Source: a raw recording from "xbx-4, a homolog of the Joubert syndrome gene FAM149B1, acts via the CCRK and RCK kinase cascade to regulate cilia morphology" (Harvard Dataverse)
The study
The authors film GFP-tagged XBX-4, the worm homolog of the Joubert syndrome protein FAM149B1, in sensory cilia of live wild-type and dyf-18 mutant worms (DYF-18 is the worm CCRK kinase). The movies were collected for kymographs and particle velocity measurements in amphid, phasmid and AWA cilia. All recordings were deposited, including ones the authors filed as not moving or discarded.

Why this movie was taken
It is one of several wild-type recordings of phasmid cilia, in the tail. Grey is GFP::XBX-4 (488 nm), expressed from the xbx-4 promoter; promoter and tag order are inferred from the file name. The field can also include dendrites and tissue autofluorescence. Single plane, one panel, 512 x 512 px, 0.133 µm per pixel, 268 frames about 0.301 s apart, 0 to 80.3 s. No stimulus is recorded; age, immobilisation and body orientation are unknown. Display is fixed contrast with gamma 0.5 and light smoothing, without bleach correction; bright spots may clip. The stack was probably motion-aligned, so shifting black borders and whole-image jumps or rotations can be artefacts.

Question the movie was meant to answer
Where is GFP::XBX-4 in wild-type phasmid cilia, and do any particles move along them, in which direction and how fast?

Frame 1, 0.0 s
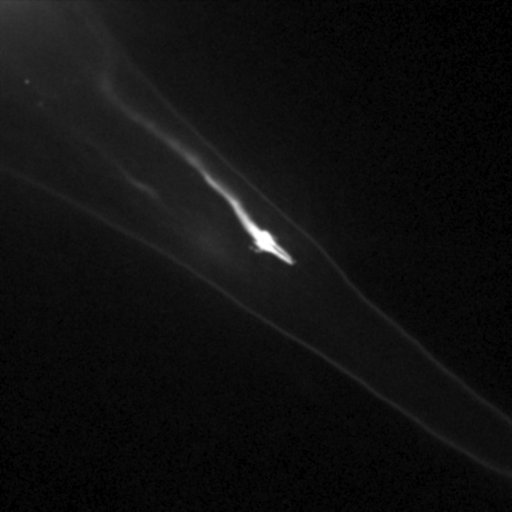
This is one of the worm's paired tail sense organs, the phasmid. Its neurons, PHA and PHB, each send a dendrite toward the tail tip, ending in a cilium wrapped by sheath and socket glia. Cilia make no protein of their own, so cargo comes down the dendrite, docks at the ciliary base and enters on intraflagellar transport (IFT) trains. In other worm studies kinesin-II and OSM-3 carry trains tipward at about 0.7 µm/s in the middle segment, OSM-3 alone goes faster in the distal segment, and dynein-2 brings them back at about 1.7 µm/s [PMC5331336]. DYF-18/CCRK belongs to a kinase pathway that tunes IFT and cilium length; the movie asks whether GFP::XBX-4 rides these trains or stays put.

At the start, XBX-4 is concentrated at the dendrite tip and ciliary base. Two closely parallel processes, probably the PHA and PHB cilia, project about 3.5 µm beyond that swelling, and small spurs leave its sides; the longest ends in a separate small bead. XBX-4 also fills the last stretch of dendrite, fading toward the cell bodies, although focus may contribute. The fainter strand across the tail is probably the other phasmid's dendrite, out of focus. The base is clipped, so its XBX-4 content cannot be ranked, and one frame cannot show transport.

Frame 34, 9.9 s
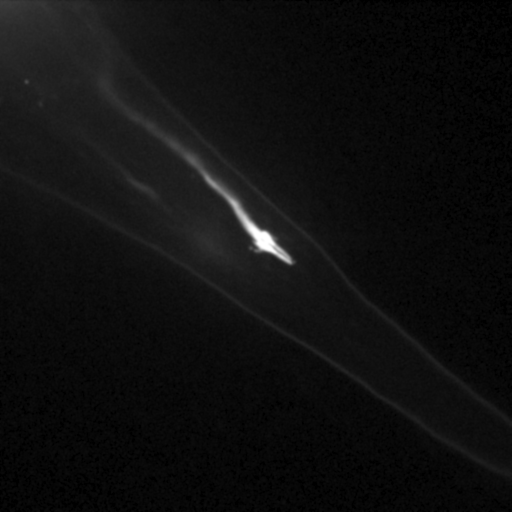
XBX-4 holds a steady distribution over these ten seconds: the dendrite tip and ciliary base stay heavily loaded, both cilia stay filled to the same end point, and the side spurs, with the bead on the longest, keep their places. No XBX-4 particle can be followed along either cilium or down the dendrite. The slit between the two cilia looks slightly clearer, but the cilia and the body outline both fade by about a tenth, so bleaching is a likelier cause than XBX-4 leaving.

A steady pattern does not mean static molecules. At 0.7 µm/s, a train would cross the roughly 3.5 µm of labelled cilium in about 5 s, so several could have passed while entry and return balanced, provided each carried only a small part of the local XBX-4. XBX-4 could equally be anchored or diffusing.

The labelled length is shorter than the 7-8 µm reported for whole phasmid cilia [PMC4749664, PMC11043347], so XBX-4 may be sparse in the distal segments, unless these leave the focal plane.

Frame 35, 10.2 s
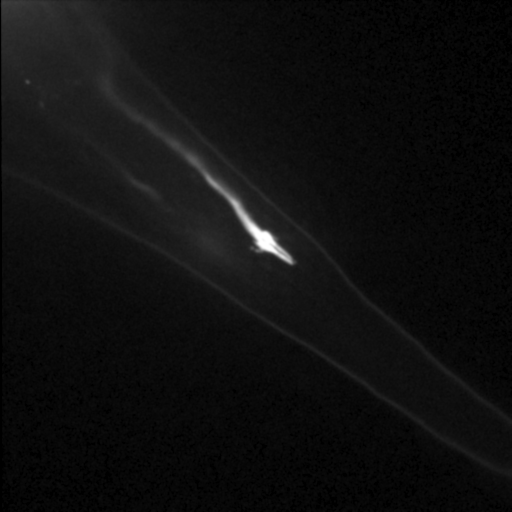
XBX-4 does not visibly redistribute in this 0.3 s: the dendrite tip and ciliary base stay loaded, both cilia end at the same place relative to the base, and the side spurs persist. The dendrite, cilia and body outline all shift together by about 0.13 µm, so the whole tail moved or was realigned. The cilia themselves did not bend or extend, as expected for immotile sensory cilia.

This interval is too short to rule out transport. A train at the 0.7 µm/s known from other worm studies would advance only about 0.2 µm, little more than the tail's shift and less than the optical blur. What the pair does show is that the large XBX-4 pool at the base neither empties nor surges on this timescale, as far as its clipped signal can tell. That fits a retained pool, or one where arrival and departure balance.

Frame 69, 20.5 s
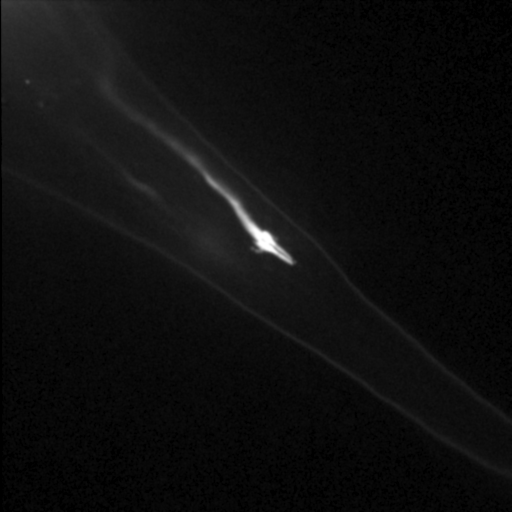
XBX-4 keeps its distribution in the cilia for another ten seconds: the dendrite tip and ciliary base stay heavily loaded, and both cilia remain filled to the same end point. About four successive crossings of the labelled stretch at IFT speed would fit into these 20 s, so any traffic must be close to balanced, or most XBX-4 is retained or diffusing. No particle can be followed; a tipward train holding more than roughly 5-7% of the local cilium signal would have stood out.

The dendrite also keeps a smooth gradient with no bright packet advancing toward the cilia. This suggests that much of its XBX-4 is dispersed in the cytoplasm or carried in units too small to resolve here, rather than delivered in large pulses. The longest side spur holds its bead about 0.8 µm out from its root for most of the interval, so it is an extension of the dendrite ending rather than cargo in transit. In the last second or two the bead starts inward, by about 0.1 µm, and now looks like a prong joined to the spur. The slightly weaker dendrite matches the fading body outline, so bleaching explains it better than depletion of the supply.

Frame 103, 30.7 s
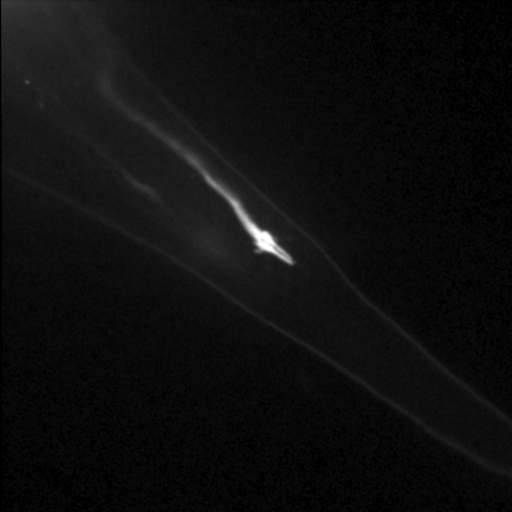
The dendritic ending pulls in part of its edge: the bead at the end of the side spur draws back toward its root until the two merge into one blunt stub. The spur's reach shortens by about 0.65 µm, fastest between about 25 and 29 s at roughly 0.1-0.15 µm/s. The XBX-4 signal moves with it: the root brightens as the outer part empties, and the total in the spur changes little once bleaching is allowed for. The prong therefore did not simply bleach or drop out of focus, and the neighbouring cilia and the spur on the opposite side stay equally sharp. The ending is probably retracting a fine membrane protrusion, although one swinging toward the viewing axis would also look shorter. The movement is several times slower than an IFT motor and lies outside the cilium, so nothing links it to IFT.

In the main compartments XBX-4 stays put. The dendrite tip and base remain loaded, both cilia keep the same end point, and no particle can be followed along them. The cilia have lost about a quarter of their signal, the same share as the body outline, which fits bleaching rather than XBX-4 leaving.

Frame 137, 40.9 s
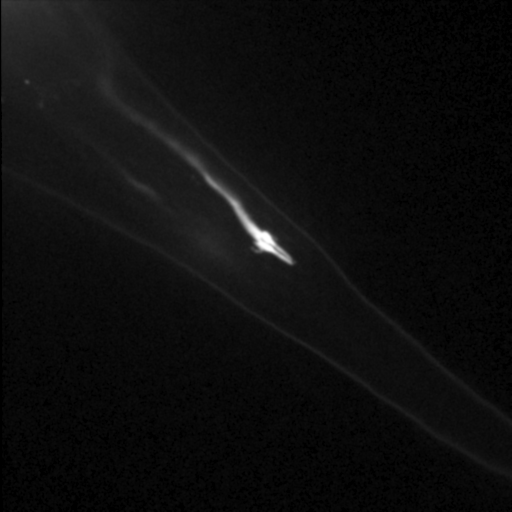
The dendritic ending sends its side spur out again. The spur stays drawn in until about 33 s, then its outer part re-extends over the next several seconds, regaining about 0.4 µm as a thin prong by 40.9 s. XBX-4 moves outward with it: the outer part refills while the root dims, and the spur's total, corrected for bleaching, barely changes. The same protrusion is therefore probably flexing or re-extending, more slowly than it withdrew. A single plane cannot separate growth from a change of tilt, but a plain loss of focus would not have concentrated the signal at the root first.

The main XBX-4 pools hold. The dendrite tip and base stay loaded, and both cilia keep the same end point with the slit between them visible throughout. No particle can be followed toward the tip or back. At 40 s, this still favours retained or dispersed XBX-4, or closely balanced traffic, without ruling out small IFT-borne units hidden in the strong signal.

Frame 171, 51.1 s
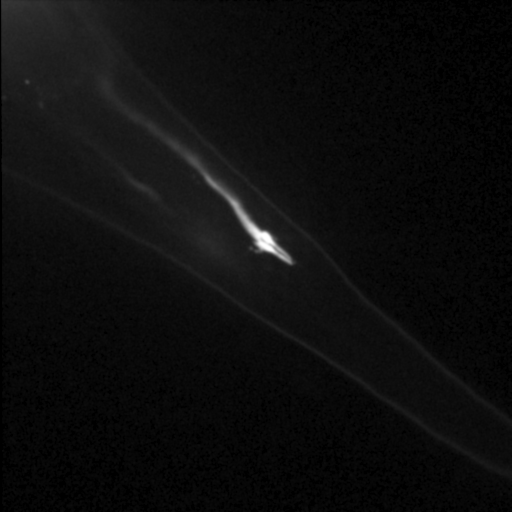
The dendritic ending completes the re-extension of its side spur. The prong's outer end moves out another 0.2 µm by about 46-48 s, its middle thins, and an XBX-4 bead again sits about 0.8 µm from the root, where it was at the start of the recording. The bead then stays there. It is probably a swelling on a fine membrane protrusion whose thin neck is close to the resolution limit. In other worm work, ciliated neurons bud vesicles from the membrane around the ciliary base into surrounding glia, beginning with a protrusion whose neck narrows and ending in scission within seconds to minutes [PMC8492061], so an early stage of budding is conceivable. However, no bead is seen to separate and move away here, and a bead that returns to its old place fits a flexing or retracting protrusion better.

The cilia do not share in this change. XBX-4 still fills both to the same end point, the base stays loaded, and no particle can be followed in either direction. At 51 s, that extends the case for a retained, dispersed or closely balanced XBX-4 pool.

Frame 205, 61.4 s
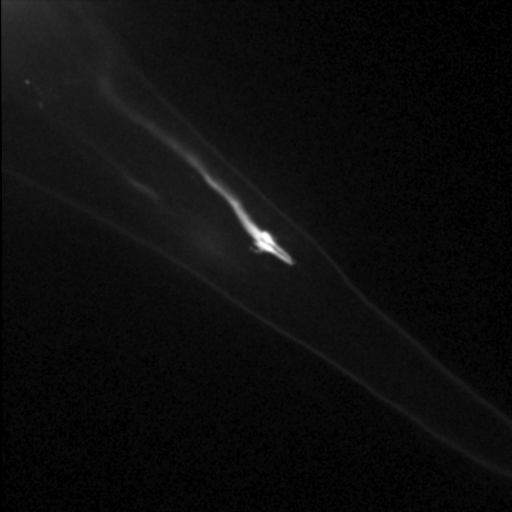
The dendritic ending has not shed the bead at its side spur. The bead keeps its place about 0.8 µm from the root for the whole interval, to within about 0.1 µm, and a faint bridge of XBX-4 joins it to the root, sometimes clearly enough to look like a prong. Its slow dimming matches that of the rest of the ending, so bleaching accounts for it. Early budding is therefore unlikely, and a fine protrusion that has come back to rest fits better.

The cilia keep their XBX-4 out to the same end point, with no visible build-up or loss at the tips. In other systems, IFT trains are remodelled at the tip before they return [PMC5662288], so strongly unbalanced delivery might have left a growing tip pool. None has appeared in a minute, although the labelled ends may not be the true tips. No particle can be followed along the cilia or dendrite, so retention, diffusion and balanced traffic all remain possible.

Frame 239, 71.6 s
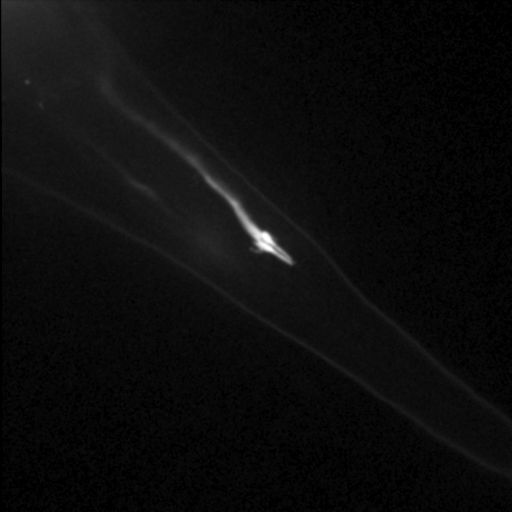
XBX-4 again holds its distribution. The dendrite tip and ciliary base stay loaded, both cilia remain filled to the same end point, and no particle can be followed toward the tip or back. At 0.7 µm/s, a tipward train would spend about 5 s in this labelled stretch, long enough to draw a track, yet none appears even for trains carrying only 5-7% of the local signal. This argues against bright XBX-4 trains, but not against small ones carrying a minor share of a mostly retained or diffusing pool. Faster dynein-driven returns are harder to exclude, because they cross in about 2 s. The clipped base could still hide exchange with the dendrite.

The side spur keeps its outer bead and faint bridge in place, moving by no more than about 0.1 µm, with no bead leaving. The dendrite, the probable opposite phasmid dendrite and the body outline dim side by side, to about 60-70% of their starting signal. That fits bleaching better than a falling XBX-4 supply.

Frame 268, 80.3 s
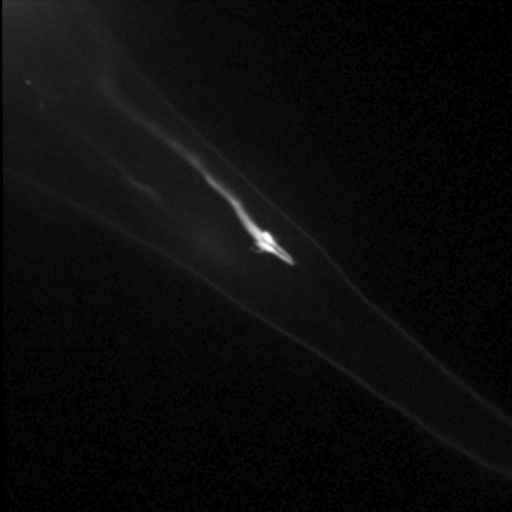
XBX-4 ends the recording distributed much as it began: concentrated at the dendrite tip and ciliary base, filling both cilia to the same end point, and fading up the dendrite. At the IFT speed known from other worm studies, a train needs about 5 s for this labelled stretch, so these last 9 s cover nearly two crossings. No XBX-4 peak can be followed tipward or back, and none builds up at the visible ends. Over the whole recording no continuous track appears in either cilium, although a tipward train holding about 5-7% of the local signal, or a rapid returning one holding about 15%, would have shown. Most XBX-4 is therefore probably retained or diffusing, with any IFT-borne share small. No direction or speed can be given.

As bleaching relieves the clipped base, the swelling now resolves into two XBX-4-rich lobes, each continuing into one cilium, as expected if PHA and PHB each hold a pool at their own ciliary base. At the ending's edge, the side spur's bead still sits faintly joined to its root.

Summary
PHA and PHB end in paired phasmid cilia, which detect chemicals and depend on their dendrites for protein. In other worm studies, IFT motors carry cargo from the ciliary base to the tip and back. From 0 to 80.3 s, XBX-4 stayed concentrated at the dendrite tips and ciliary bases, filled two parallel processes for about 3.5 µm beyond that swelling, and faded up the dendrite. The labelled cilia neither lengthened nor shortened, and no growing tip pool appeared.

The one clear movement was outside the cilia. A side spur at the base carries an XBX-4 bead on a thin neck. The bead held its place until about 19 s, drew back by about 0.65 µm until it merged with the root near 30 s, stayed in until about 33 s, and returned to its old position by about 46-48 s. The spur's total XBX-4 barely changed once bleaching is allowed for, so the signal moved rather than faded or lost focus. No bead detached. Over the recording the cilia dimmed to about half and the body outline to about 60%, which fits bleaching. The steady ciliary pattern could reflect retained or diffusing XBX-4, or balanced traffic of small units.

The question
The movie shows location clearly: GFP::XBX-4 occupies the distal dendrite, is concentrated at the dendrite tip and ciliary base, and extends into both probable phasmid cilia, throughout. Early clipping prevents a base-to-cilium ratio.

No particle moves detectably along either cilium or the last stretch of dendrite in any of the 268 frames, so there is no direction or speed to report. The limits are useful: a tipward train at 0.5-1 µm/s holding about 5-7% of the local cilium signal would have left a visible track, as would a returning one at 1.2-1.7 µm/s holding about 15%. Smaller or faster units, and exchange within the clipped base, remain possible. Bleaching a cilium and watching recovery would separate retention from diffusion and weak transport.

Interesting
First, the labelled processes reach about 3.5 µm past the swelling, less than half the 7-8 µm reported for whole phasmid cilia [PMC4749664, PMC11043347]. Two other wild-type recordings of this set show a similar 3-4 µm. XBX-4 may be sparse in distal segments, where doublet microtubules give way to singlets. Confidence is moderate to low, because the last 1-2 µm of phasmid cilia is commonly bent out of focus [PMC5331336]. Z-stacks with a membrane and a transition-zone marker would test it.

Second, the slit between the cilia reaches further into the swelling by 40.9 s and divides it into two lobes by 80.3 s. Each lobe leads into one cilium, so they are probably the separate PHA and PHB endings, revealed as bleaching relieves clipping. In other work, IFT motors and cargo wait in a diffusive pool at the same place before docking [PMC11043347]. Confidence is moderate. Low-exposure imaging with neuron-specific markers would test it.

Third, the side spur withdrew and re-extended in about 30 s, fastest at roughly 0.1-0.15 µm/s. It is probably a fine protrusion of the periciliary membrane, perhaps contacting glia, that retracted or swung. I am fairly sure that it moved, but unsure whether it shortened or only tilted. Fast z-stacks with neuronal membrane and glial markers would decide.

